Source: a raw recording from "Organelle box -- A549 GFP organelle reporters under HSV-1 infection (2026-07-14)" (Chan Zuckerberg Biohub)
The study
Live human A549 lung adenocarcinoma cells, each well carrying one GFP-tagged organelle marker, are filmed uninfected or after infection with mCherry-tagged herpes simplex virus 1 at MOI 3, on a spinning-disk confocal.

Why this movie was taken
It is one uninfected control field, of 17 control and 32 infected fields filmed with this marker, collected so that infected wells have a comparison. Four panels show one field. Top left: GFP-tagged ATP1B3, a plasma membrane marker, as a maximum projection that may not span the cells' whole depth. Top right: label-free phase, one plane. Bottom left: the virus's mCherry channel, one plane; no virus was added to this well. Bottom right: Hoechst (DNA), one plane. There are 7 frames, 3 h apart, from 0 to 18 h, timed from when virus was added to the infected wells; 0.351 µm per pixel. Cells can move, divide or detach unseen between frames. Fluorescence has fixed contrast with gamma 0.7, and the brightest parts can saturate. Bleaching, drift and focus are not corrected. Fields of one well may overlap and are not independent replicates. The field was not chosen for what it shows and may be uneventful.

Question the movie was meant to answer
Without virus, what do the ATP1B3 signal, the cells and their nuclei look like over 18 h, and does anything change?

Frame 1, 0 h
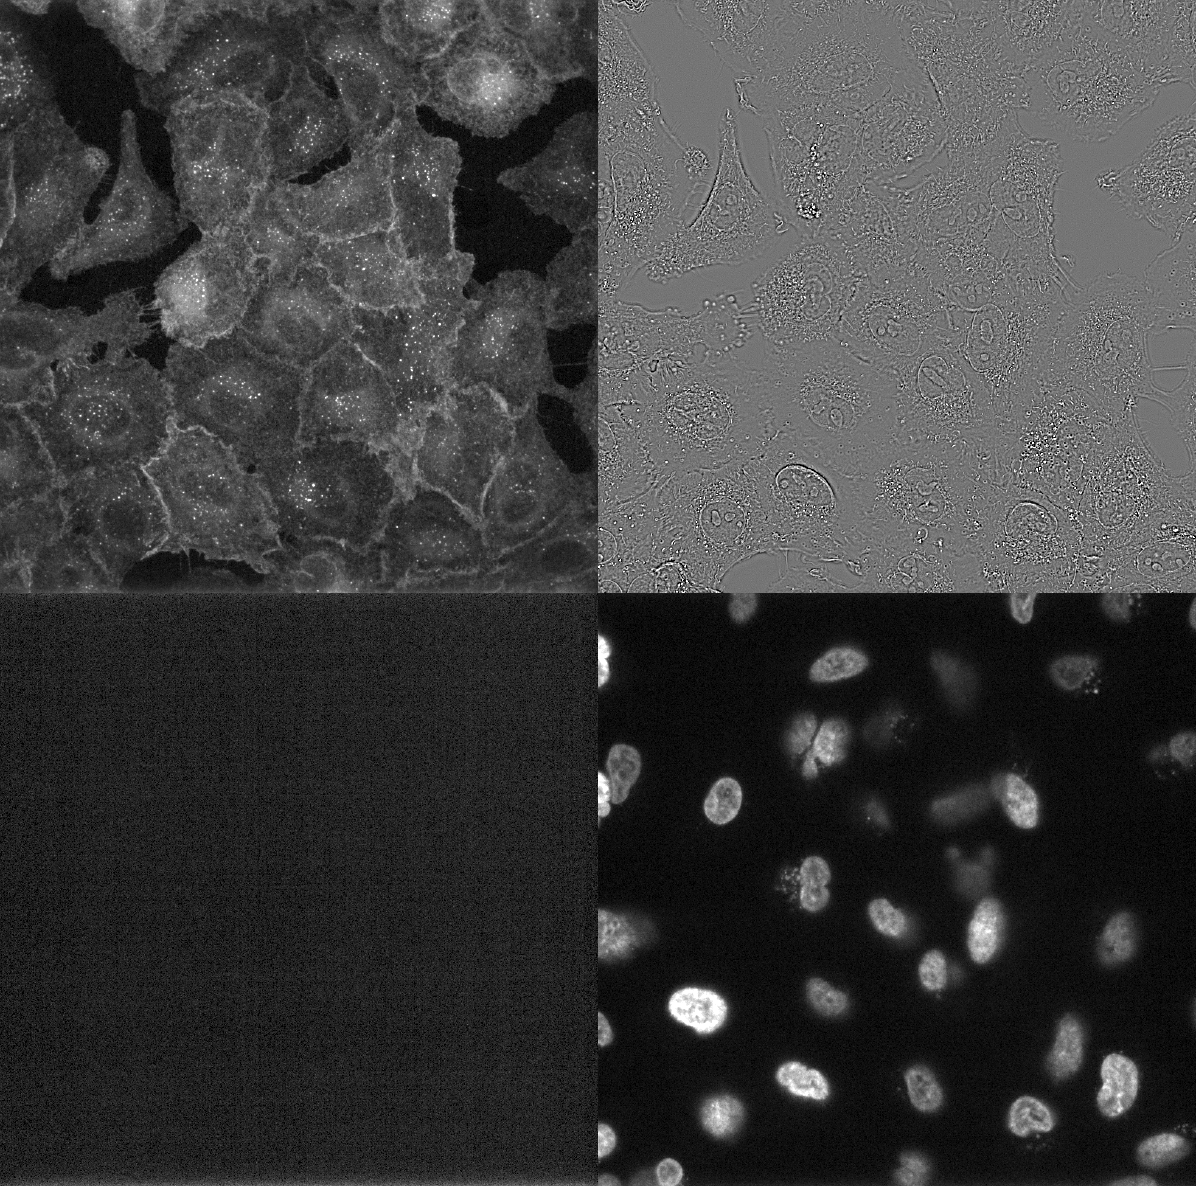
These A549 cells, an epithelial line derived from a lung tumour, are spread as a nearly continuous sheet and appear to be in interphase. ATP1B3 is the β3 subunit of the Na⁺/K⁺-ATPase. In other work, β subunits pair with the catalytic α subunit in the ER and help deliver the pump to the cell surface, where it maintains the sodium and potassium gradients; surface pumps are also endocytosed, then recycled or degraded. The pattern here fits that traffic: ATP1B3 spreads over the cell surfaces, is strongest along many cell-cell contacts and ruffled free edges, and also sits in puncta often clustered near the nucleus, probably endosomes, lysosomes or Golgi-derived carriers. A few cells glow more over their centres, perhaps because they are thicker or express more tag.

Around the gaps, cells extend tapered ends and fine fibres, suggesting active adhesion and migration. Phase shows nucleoli and granular cytoplasm, and Hoechst shows mostly smooth oval nuclei, some indented or lobed, with no clear mitotic figure. The dimmest, blurred nuclei probably lie outside the focal plane. Hoechst specks beside some nuclei may be dye held in lysosomes. The mCherry channel shows no cell-shaped signal, as expected without virus. The series tests how much this baseline shifts through ordinary growth, movement and imaging.

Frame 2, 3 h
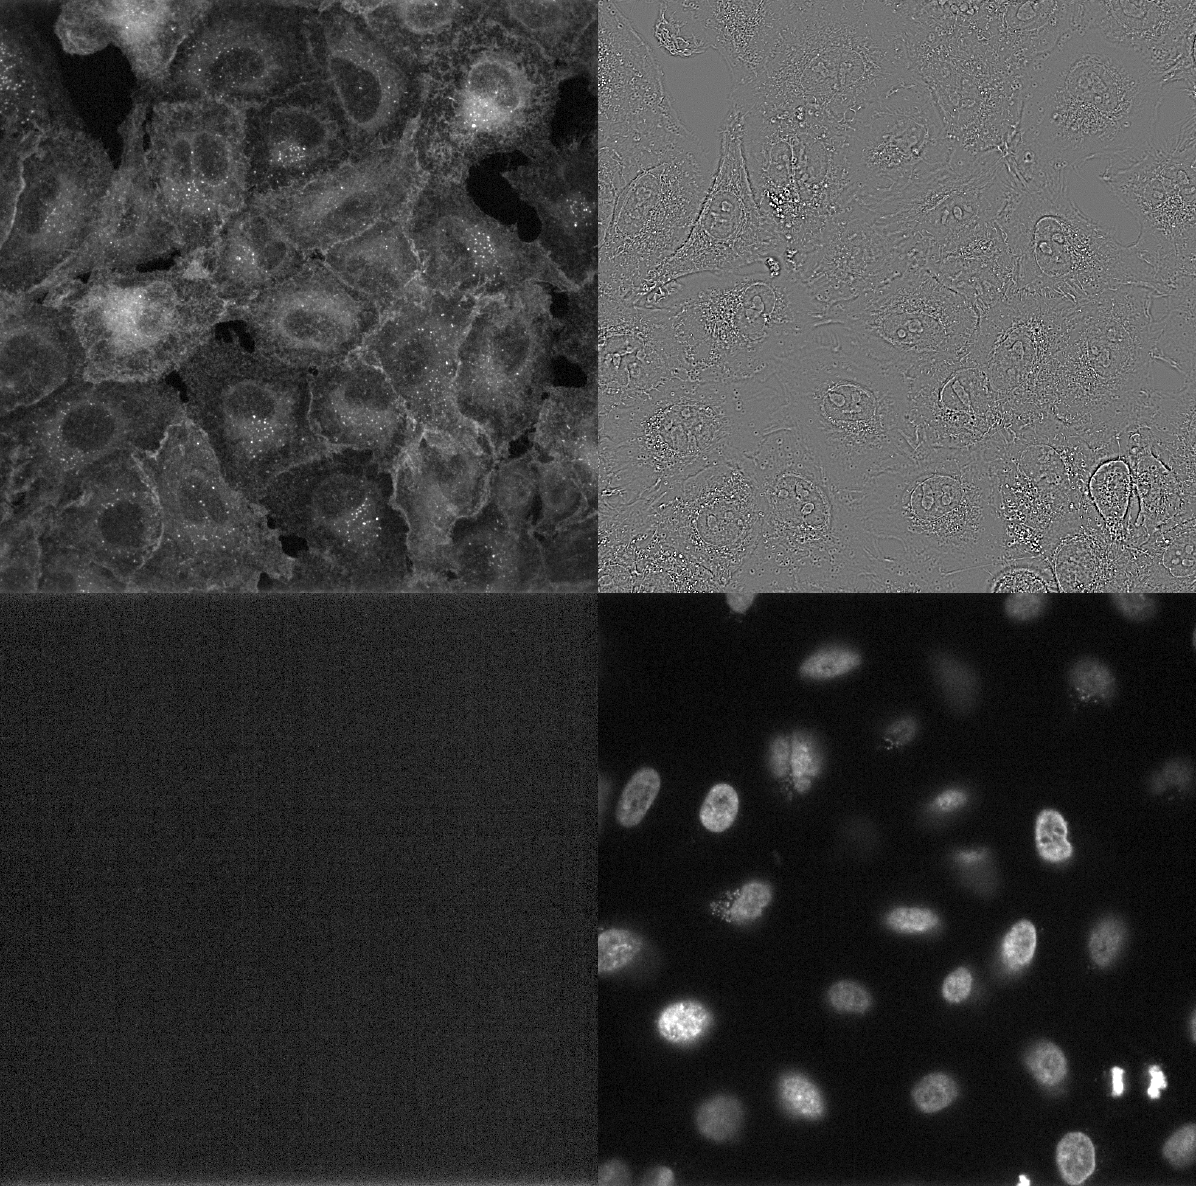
The uninfected sheet is now proliferating and closing its gaps. Near one side, a cell is in late anaphase or telophase: Hoechst shows two compact, parallel chromosome masses, while phase and ATP1B3 outline two rounded daughter profiles around them. Paired plates favour mitosis over apoptotic condensation. A rounded cell at the field edge also holds condensed chromatin and is probably mitotic, though it is cut off. Mother cells cannot be identified securely across 3 h.

Elsewhere, cells spread and migrate into open spaces, so most gaps shrink. The cell with bright ATP1B3 beside the left gap has flattened and moved into it, its nucleus and neighbouring Hoechst specks moving along. Such spreading probably relies on actin-driven protrusion and new adhesions.

ATP1B3 remains at ruffled borders and in perinuclear puncta. Nuclei now stand out as dark ovals within a cytoplasmic haze; a shifted projection depth could produce this without altered trafficking. The mCherry channel remains without cell-shaped signal.

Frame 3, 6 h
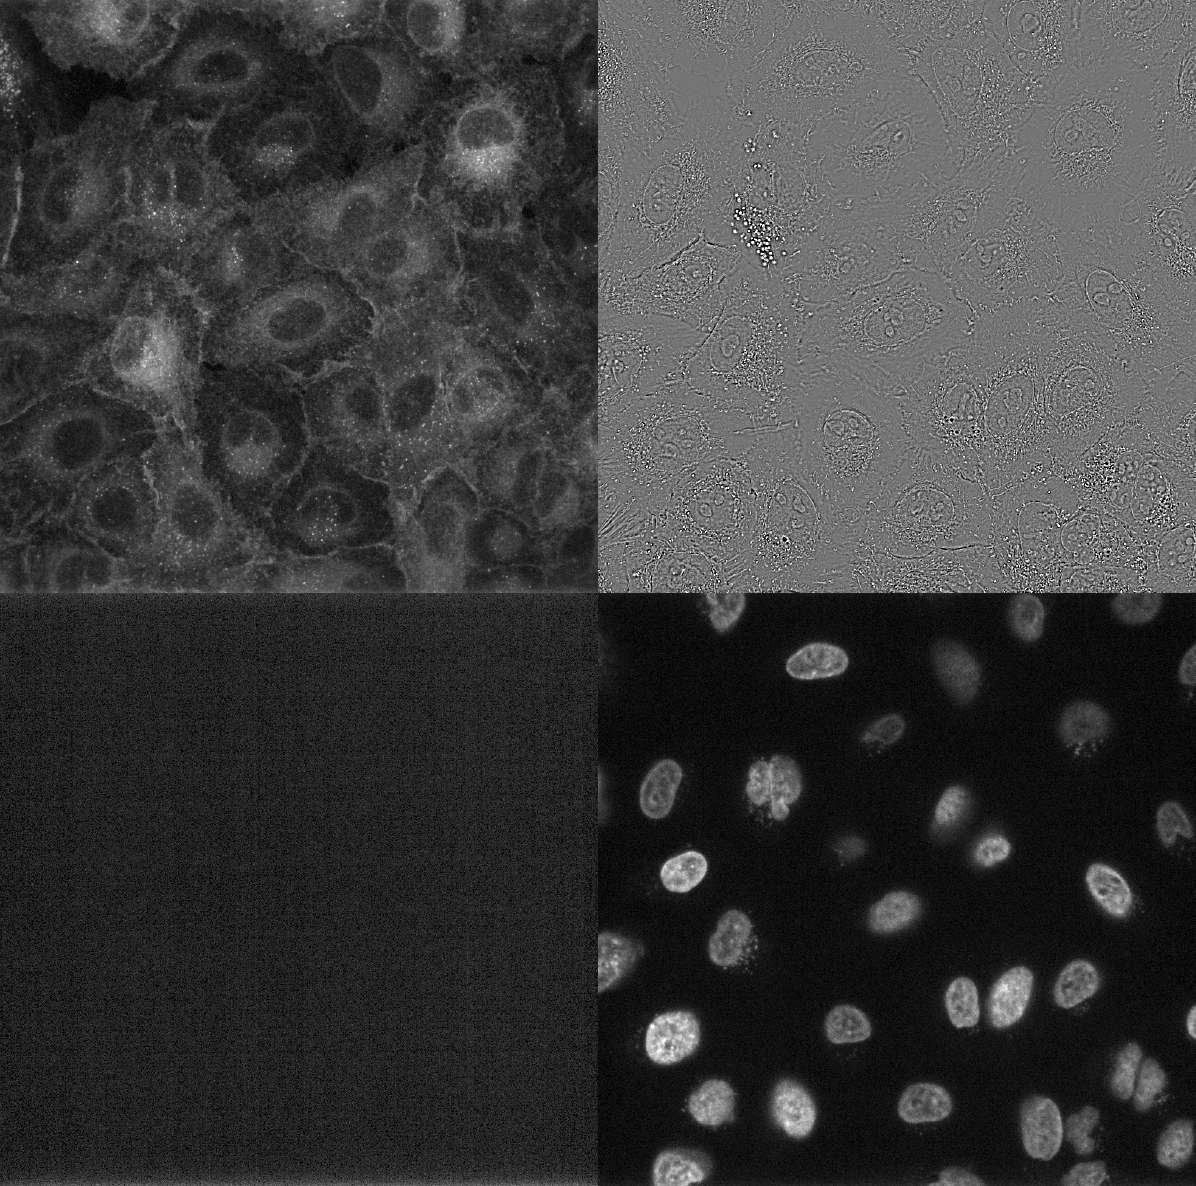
The uninfected sheet completes a division and closes nearly all its gaps, which now occupy about 1% of the field. Where the two chromosome plates separated, two closely apposed nuclei carry decondensed chromatin within flattened cytoplasm. They are probably the daughters, which have rebuilt their nuclear envelopes and re-adhered; only a faint ATP1B3 strip lies between them. No nucleus now looks mitotic. A small lobed nucleus near the lower edge may descend from the mitotic edge cell, but that cell's fate remains uncertain.

Cells still migrate. The tapered cell, probably the same one, moves roughly 25 µm and broadens, while neighbours spread over the open spaces. In the bright ATP1B3 cell, the perinuclear ATP1B3 pool and the Hoechst specks shift together to the nucleus's opposite side, suggesting that its endosome, lysosome or Golgi cluster repositions as the cell moves. The persistent multilobed nucleus has more refractile granules beside it, perhaps lipid droplets or vacuoles.

ATP1B3 dims across whole cells as well as along borders, to about three quarters of its 0 h level. Thinner, more spread cells, fewer ruffles, bleaching or focus could explain this, so it does not by itself show that pumps left the surface. mCherry remains at background.

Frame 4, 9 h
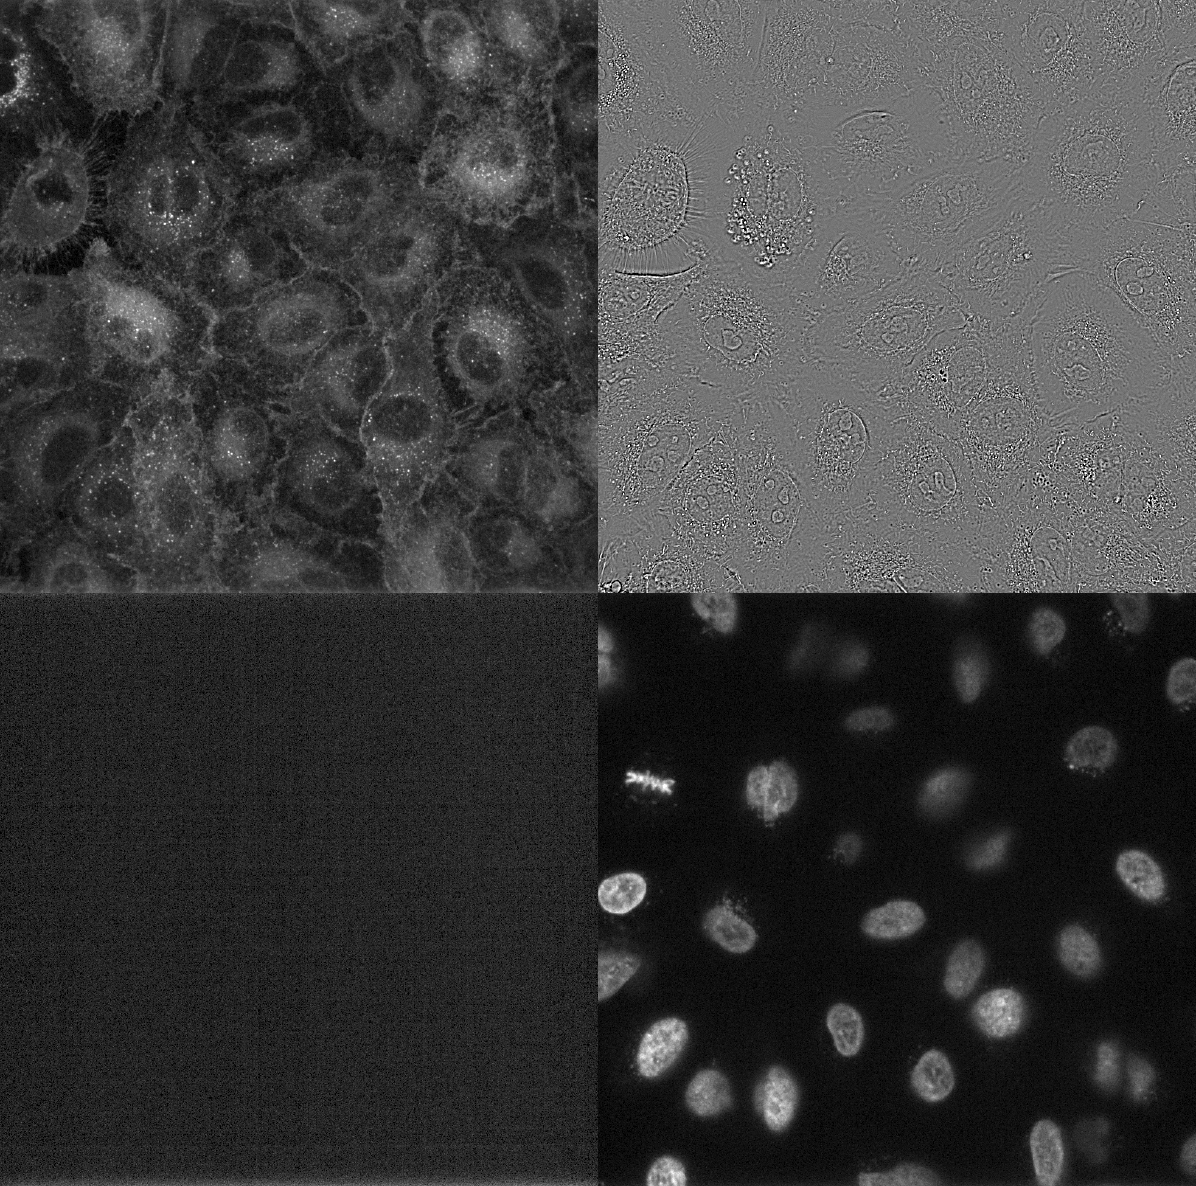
A cell at the left edge has entered mitosis and is at metaphase, or on the verge of anaphase. Its condensed chromosomes form a narrow, edge-on plate with arms projecting from it, probably held there by a bipolar spindle. An interphase nucleus lay almost exactly there at 6 h, so this is probably the same cell, which rounded up and condensed its chromatin within 3 h. ATP1B3 outlines many thin retraction fibres radiating across newly exposed space. In other cells, such fibres keep a rounding cell tethered to its old adhesion sites and help orient the spindle (PMC9106588). The space around this cell thus probably reflects mitotic withdrawal, not death or failed spreading.

Another cell, near the upper edge, has probably divided unseen since 6 h. Its single bright oval nucleus is replaced by two fainter, blurred nuclei about 17 µm apart, probably above or below the focal plane, with a thin ATP1B3 line between them. A similar line now separates the daughters of the earlier division.

The multilobed nucleus persists while refractile granules come to surround it, suggesting continued vacuole or lipid droplet remodelling. In the cell with bright ATP1B3 near the left edge, the ATP1B3 pool and Hoechst specks shift again around the nucleus. Elsewhere, ATP1B3 keeps its border-and-puncta pattern, and mCherry stays at background.

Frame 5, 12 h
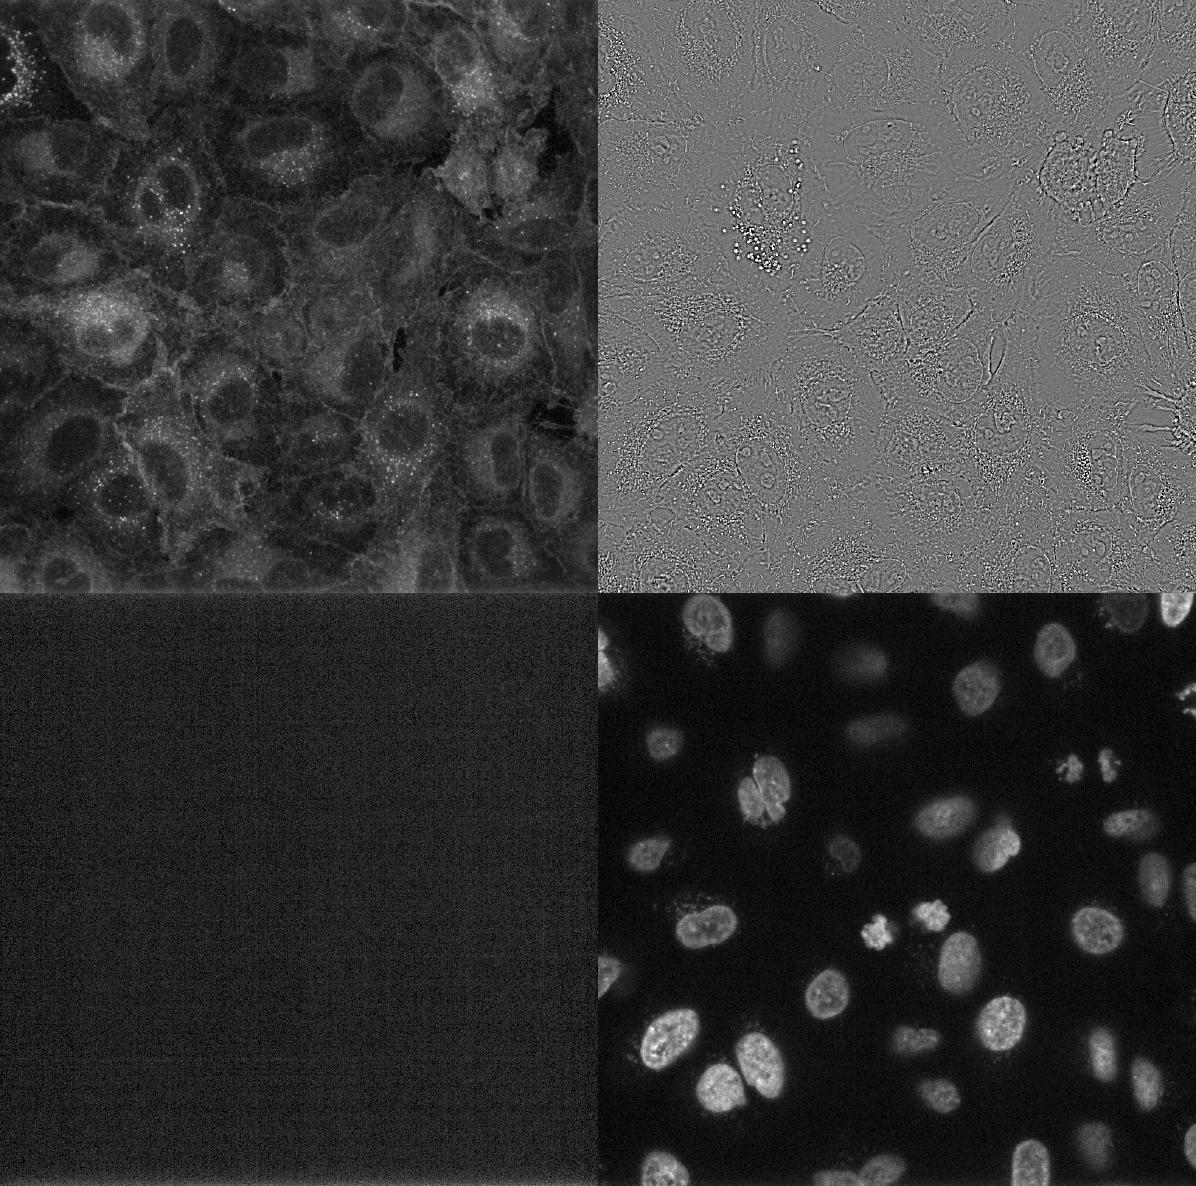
Several cells in the uninfected sheet divide within this one interval, the busiest so far. The left-edge metaphase cell has probably finished: two small interphase nuclei lie about 39 µm apart on either side of its former plate, and ATP1B3 outlines two flattened cells, with a straight shared border, filling the space it had opened. Near the centre, one interphase nucleus is replaced by two compact, lobed chromatin masses about 20 µm apart in cells already flattening, suggesting late telophase, as chromatin begins to decondense. Lower down, two small, irregular nuclei replace another, probably new daughters.

Toward the right, a cell with bright ATP1B3 is probably in late anaphase or cytokinesis. Its paired chromatin masses lie about 12 µm apart in two rounded, blebbing lobes, consistent with cortical contractility. Small bits flank both masses; dye specks are likely, since Hoechst specks lay beside this cell's nucleus at 9 h, though lagging chromosomes or apoptosis are not excluded. At the right edge, a rounded cell trailing fibres holds condensed chromatin and is probably mitotic too. A second rounded edge cell with retraction fibres may also be, but its chromatin lies out of view.

The multilobed nucleus keeps its deep clefts and three lobes, and its refractile granules persist. mCherry stays at background.

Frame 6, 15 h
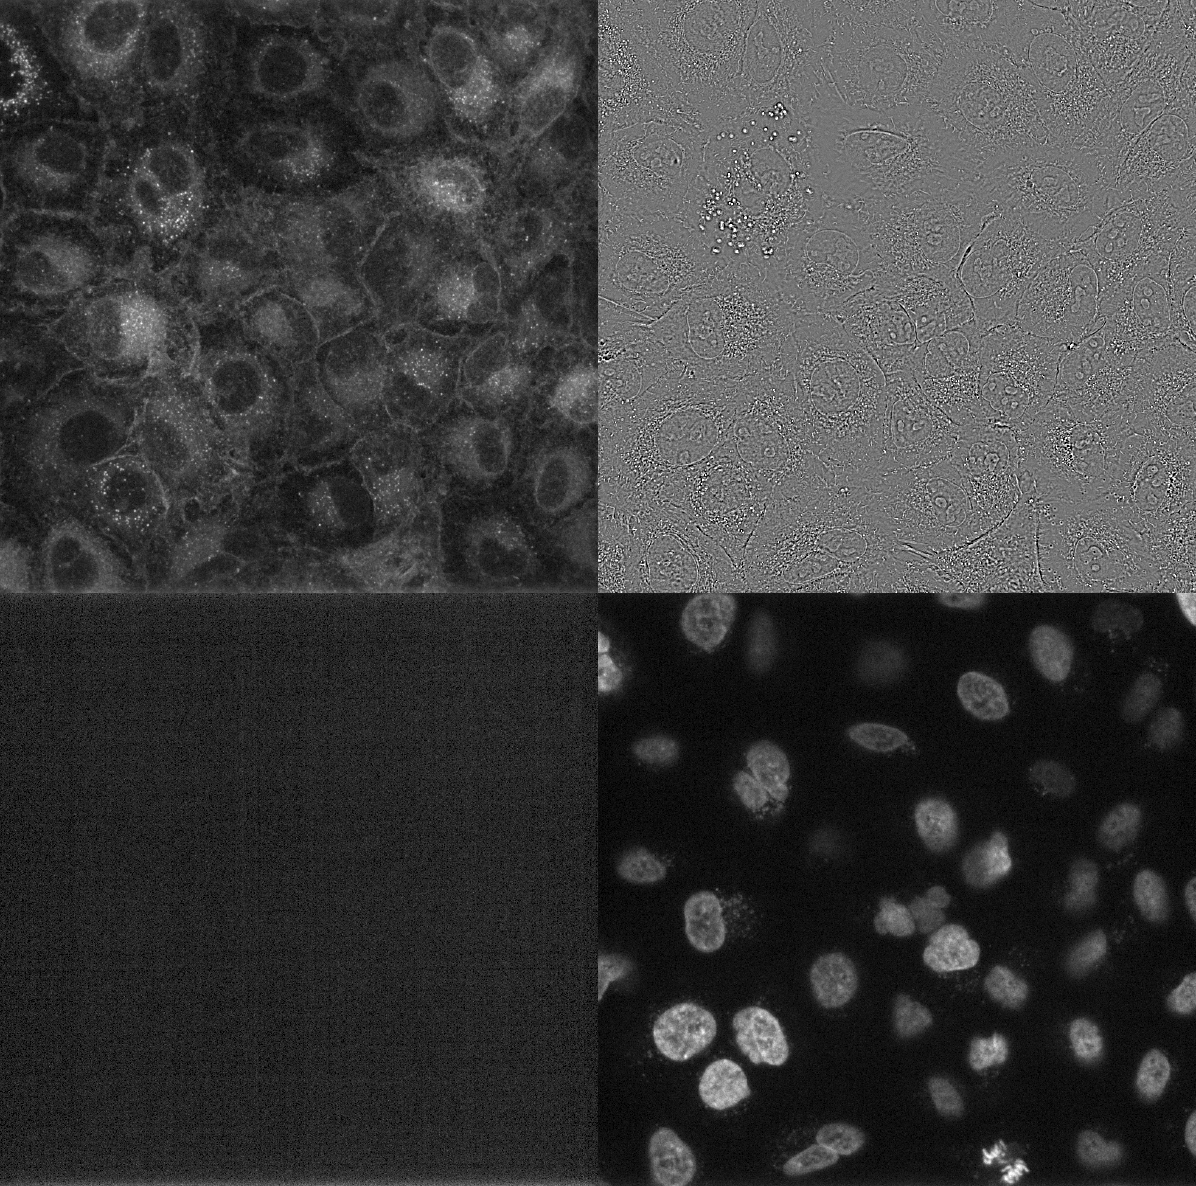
The uninfected sheet keeps dividing, and its new daughters re-spread. The central pair's chromatin has decondensed into dim, lobed nuclei lying side by side; the lobes may persist from nuclear reassembly around incompletely merged chromosome masses. Toward the right, and lower down, two round interphase nuclei have each probably been replaced by two smaller ones, suggesting divisions completed within 3 h. Near the lower edge, a cell holds bright, irregular chromatin clumps about 9 µm apart, probably in mitosis, perhaps early anaphase or a disordered prometaphase.

The blebbing pair at right has gone without visible debris. Two flattened cells with bright ATP1B3 now flank its site, about 43 µm apart; their faint nuclei are nearly equal in area, each about half the size of the mother's at 9 h. They are probably its daughters, which favours cytokinesis over apoptosis. The neighbouring gaps have closed, and the rounded right-edge cells no longer stand out, probably having re-spread.

In the bright ATP1B3 cell at left, the nucleus has turned while the ATP1B3 pool and Hoechst specks gather together on one side, again suggesting a shared perinuclear organelle cluster. The multilobed nucleus survives, its refractile granules more dispersed. mCherry remains at background.

